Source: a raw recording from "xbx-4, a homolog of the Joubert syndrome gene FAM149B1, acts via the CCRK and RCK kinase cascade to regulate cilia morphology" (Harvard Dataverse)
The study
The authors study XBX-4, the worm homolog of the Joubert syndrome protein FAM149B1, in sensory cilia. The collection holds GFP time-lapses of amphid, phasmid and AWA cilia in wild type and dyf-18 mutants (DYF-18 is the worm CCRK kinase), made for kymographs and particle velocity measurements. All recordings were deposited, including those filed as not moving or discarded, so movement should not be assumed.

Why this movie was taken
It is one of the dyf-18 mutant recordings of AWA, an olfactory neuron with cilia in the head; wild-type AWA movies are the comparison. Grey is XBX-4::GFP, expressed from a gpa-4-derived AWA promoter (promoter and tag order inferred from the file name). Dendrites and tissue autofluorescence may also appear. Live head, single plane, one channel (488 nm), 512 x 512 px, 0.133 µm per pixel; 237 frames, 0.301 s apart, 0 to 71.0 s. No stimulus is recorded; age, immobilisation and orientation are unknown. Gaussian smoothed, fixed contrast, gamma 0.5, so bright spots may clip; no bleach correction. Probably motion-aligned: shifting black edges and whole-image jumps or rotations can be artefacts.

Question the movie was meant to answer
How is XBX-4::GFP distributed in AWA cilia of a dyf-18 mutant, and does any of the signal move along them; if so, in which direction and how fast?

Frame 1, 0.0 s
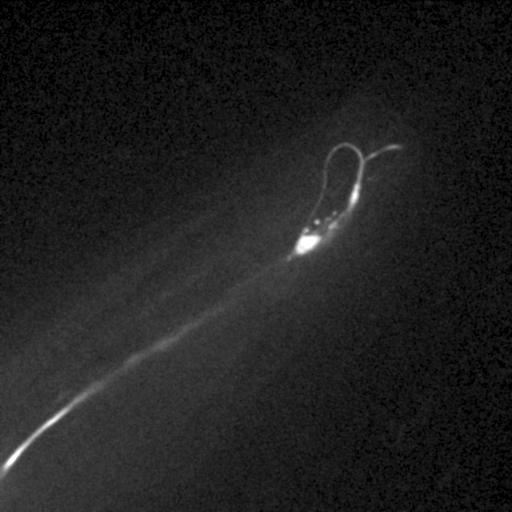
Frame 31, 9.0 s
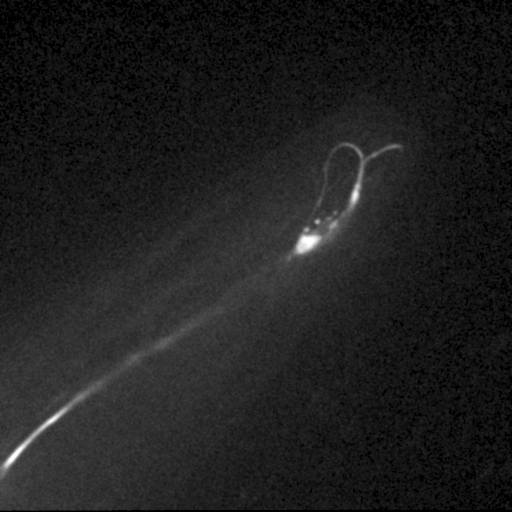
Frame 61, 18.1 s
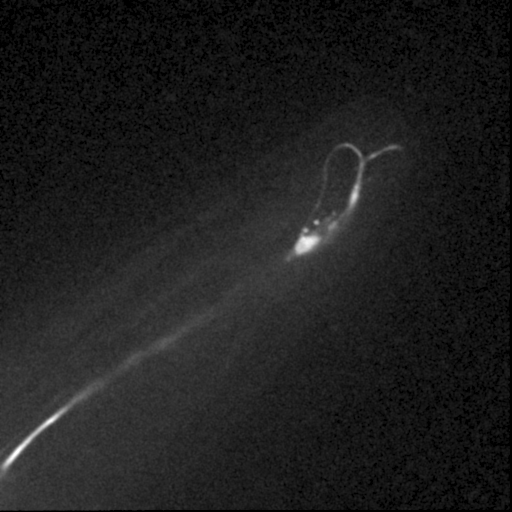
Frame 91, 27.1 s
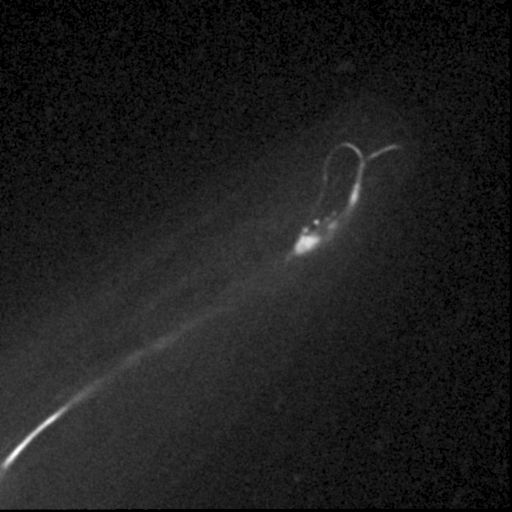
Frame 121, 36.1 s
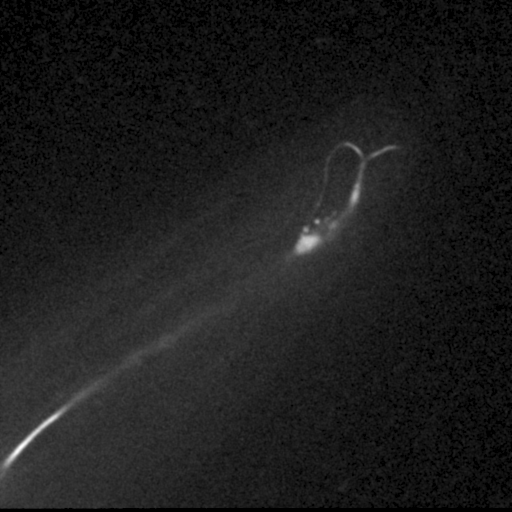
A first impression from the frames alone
One-way visible traffic without a growing pool at the limb's end. The frames and notes show XBX-4 beads running outward along the returning limb throughout, with no resolved inward run. The limb does not lengthen, and no obvious pool builds up at its far end. Material arriving for 71 s must leave somehow. Inference: XBX-4 may ride out on anterograde trains, then detach and return by diffusion or in dimmer dynein trains. Alternatively, arriving amounts may be small and bleached. Limited sensitivity remains a serious alternative.

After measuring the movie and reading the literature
Cargo moves outward; no visible pile-up follows
In one curled sensory cilium of one worm lacking the kinase DYF-18, a tagged ciliary protein travelled outward about 15 times in 71 seconds at about 0.75 micrometres per second, with no inward traffic detected and no build-up at the visible end; how it leaves was not tested.

What could not be tested comes first: there is no bleaching experiment, motor marker, z-stack or second animal with a usable limb end. The mechanism of return, and any role of DYF-18, are therefore untested.

What is seen is in 1 limb of 1 animal. A curled AWA cilium turns back toward its own base, and XBX-4::GFP moves outward along it throughout 71 s. Sloped-line averages peak at 0.75 um/s, far above shuffled controls, in 3 of 3 time thirds, with 15 outward events stronger than any inward fluctuation. The bend and distal right branch agree; the stem shows little bias. Drift is under half a pixel.

No inward run was found, within limits. A single inward track at about the median outward brightness would be seen about 70% of the time, dimmer ones mostly missed. Return of the whole load in 15-60 trains at 0.75 or 1.2 um/s was detected in 12 of 12 simulations each, the hardest case narrowly; 120 trains could hide. Faster or interrupted return was not simulated, and slight inward excesses over the shuffle control remain, which I attribute to focus flicker.

Pulses reach the visible end without a long pause. In the first 20 s, full retention predicts an end signal of about 0.14-0.16; 0.019 was seen. Later dimming is less useful, because the end drops abruptly near frame 91 and partly recovers with a brightness step at frames 177-178. One poor profile fit at the extreme end rises, though far less than predicted. Passage under the bright base cannot be tested.

The best reading is return without resolvable tracks (about 55%), with diffusion the likeliest form (about 35%). The limb baseline fits this, but its gradient is small and uneven. A hidden true tip is the strongest rival (about 27%).

Repetition is 1 of 5 for clear one-way traffic (dyf-18_022, polarity assigned by me); wt_050 is weak, two show none, one is probably not a cilium, and the end balance was tested in none.

Smoothing, single-plane imaging and line averaging could hide dim inward runs or a pool, but would not easily make outward tracks.

The deposit already holds XBX-4 kymographs and velocities; the paper could not be read. The nearest opened result is kinesin-II in Chlamydomonas, out on trains and back by diffusion. What is left is one suggestive example of that known pattern.

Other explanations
(a) Dim, numerous or fast dynein trains (about 20%, counted within untracked return): for, single trains at 0.6x outward brightness are mostly missed, slight inward excesses exist, and trains split at the tip in Chlamydomonas (PMC5662288); against, a full-load return in up to 60 trains at 0.75-1.2 um/s would have been detected.
(b) The visible end is not the true tip; the limb dives out of focus or under the bright base (about 27%): for, it fades beside the base and its end signal follows focus, and passage under the base is untestable; against, constant width to s=170 and no consistent pulse beyond s=180.
(c) Shedding into glia, known for tetraspanin cargo of AWA (PMC8492061; about 7%): no puncta seen leaving; neighbouring spots only fade.
(d) Arrivals too small or bleached (about 6%): against, about 7-fold shortfall at 20 s even with tau 40 s.
(e) Other, including processing artefact (about 5%): against, the same outward speed on differently oriented segments and little drift.

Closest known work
Nearest opened: PMC5662288 (passages): in Chlamydomonas, kinesin-II KAP-GFP moves mainly anterograde, retrograde traces are rare, and it detaches at the tip and diffuses back. Same visible pattern; differs in protein and organism, and there return by diffusion was tested (PhotoGate). Left as new: only that XBX-4::GFP in one dyf-18 AWA cilium shows one-way visible traffic without an end pool; its return is not shown.
PMC8500422 (opened, passages): CCRK-knockout human cells accumulate IFT proteins at bulged tips and shed vesicles; different proteins and cells, so not a direct contradiction.
PMC8492061 (opened, passages): AWA and other amphid neurons export tetraspanin vesicles to glia; bears on rival (c).
PMC9391949 (opened, passages): DYF-18/DYF-5 and AWA morphology.
PMC11593760 (opened, passages): IFT and AWA odorant responses.
PMC6624019 (opened; only reference-list passages returned): not informative.
PMC4519115 (search result only): GFP-tubulin enters cilia as IFT cargo and by diffusion.
PMC8692433 (source): could not be opened.

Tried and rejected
Drift, duplicates and clipping as causes. Simple Fourier direction split: contaminated by focus flicker, replaced by sloped-line averages with shuffled and injected controls. Wide-flank background at the limb end, contaminated by bright spots; close flanks used instead, themselves possibly biased near s=180, and values beyond s=182 discarded. First spectra of other movies were dominated by sample motion and redone with tilt removal. dyf-18_003 not counted as a repeat because of its speed. Earlier wording that the end simply dims was dropped: focus changes contribute. A diffusion gradient as support was dropped: it is small and uneven.
Processing: the movie is smoothed, aligned, 8-bit and single-plane, and I averaged across the path and along lines spanning at least 70% of the limb. These could hide dim, short or interrupted inward runs, and the single plane could hide a pool; they could not easily create steady outward tracks.

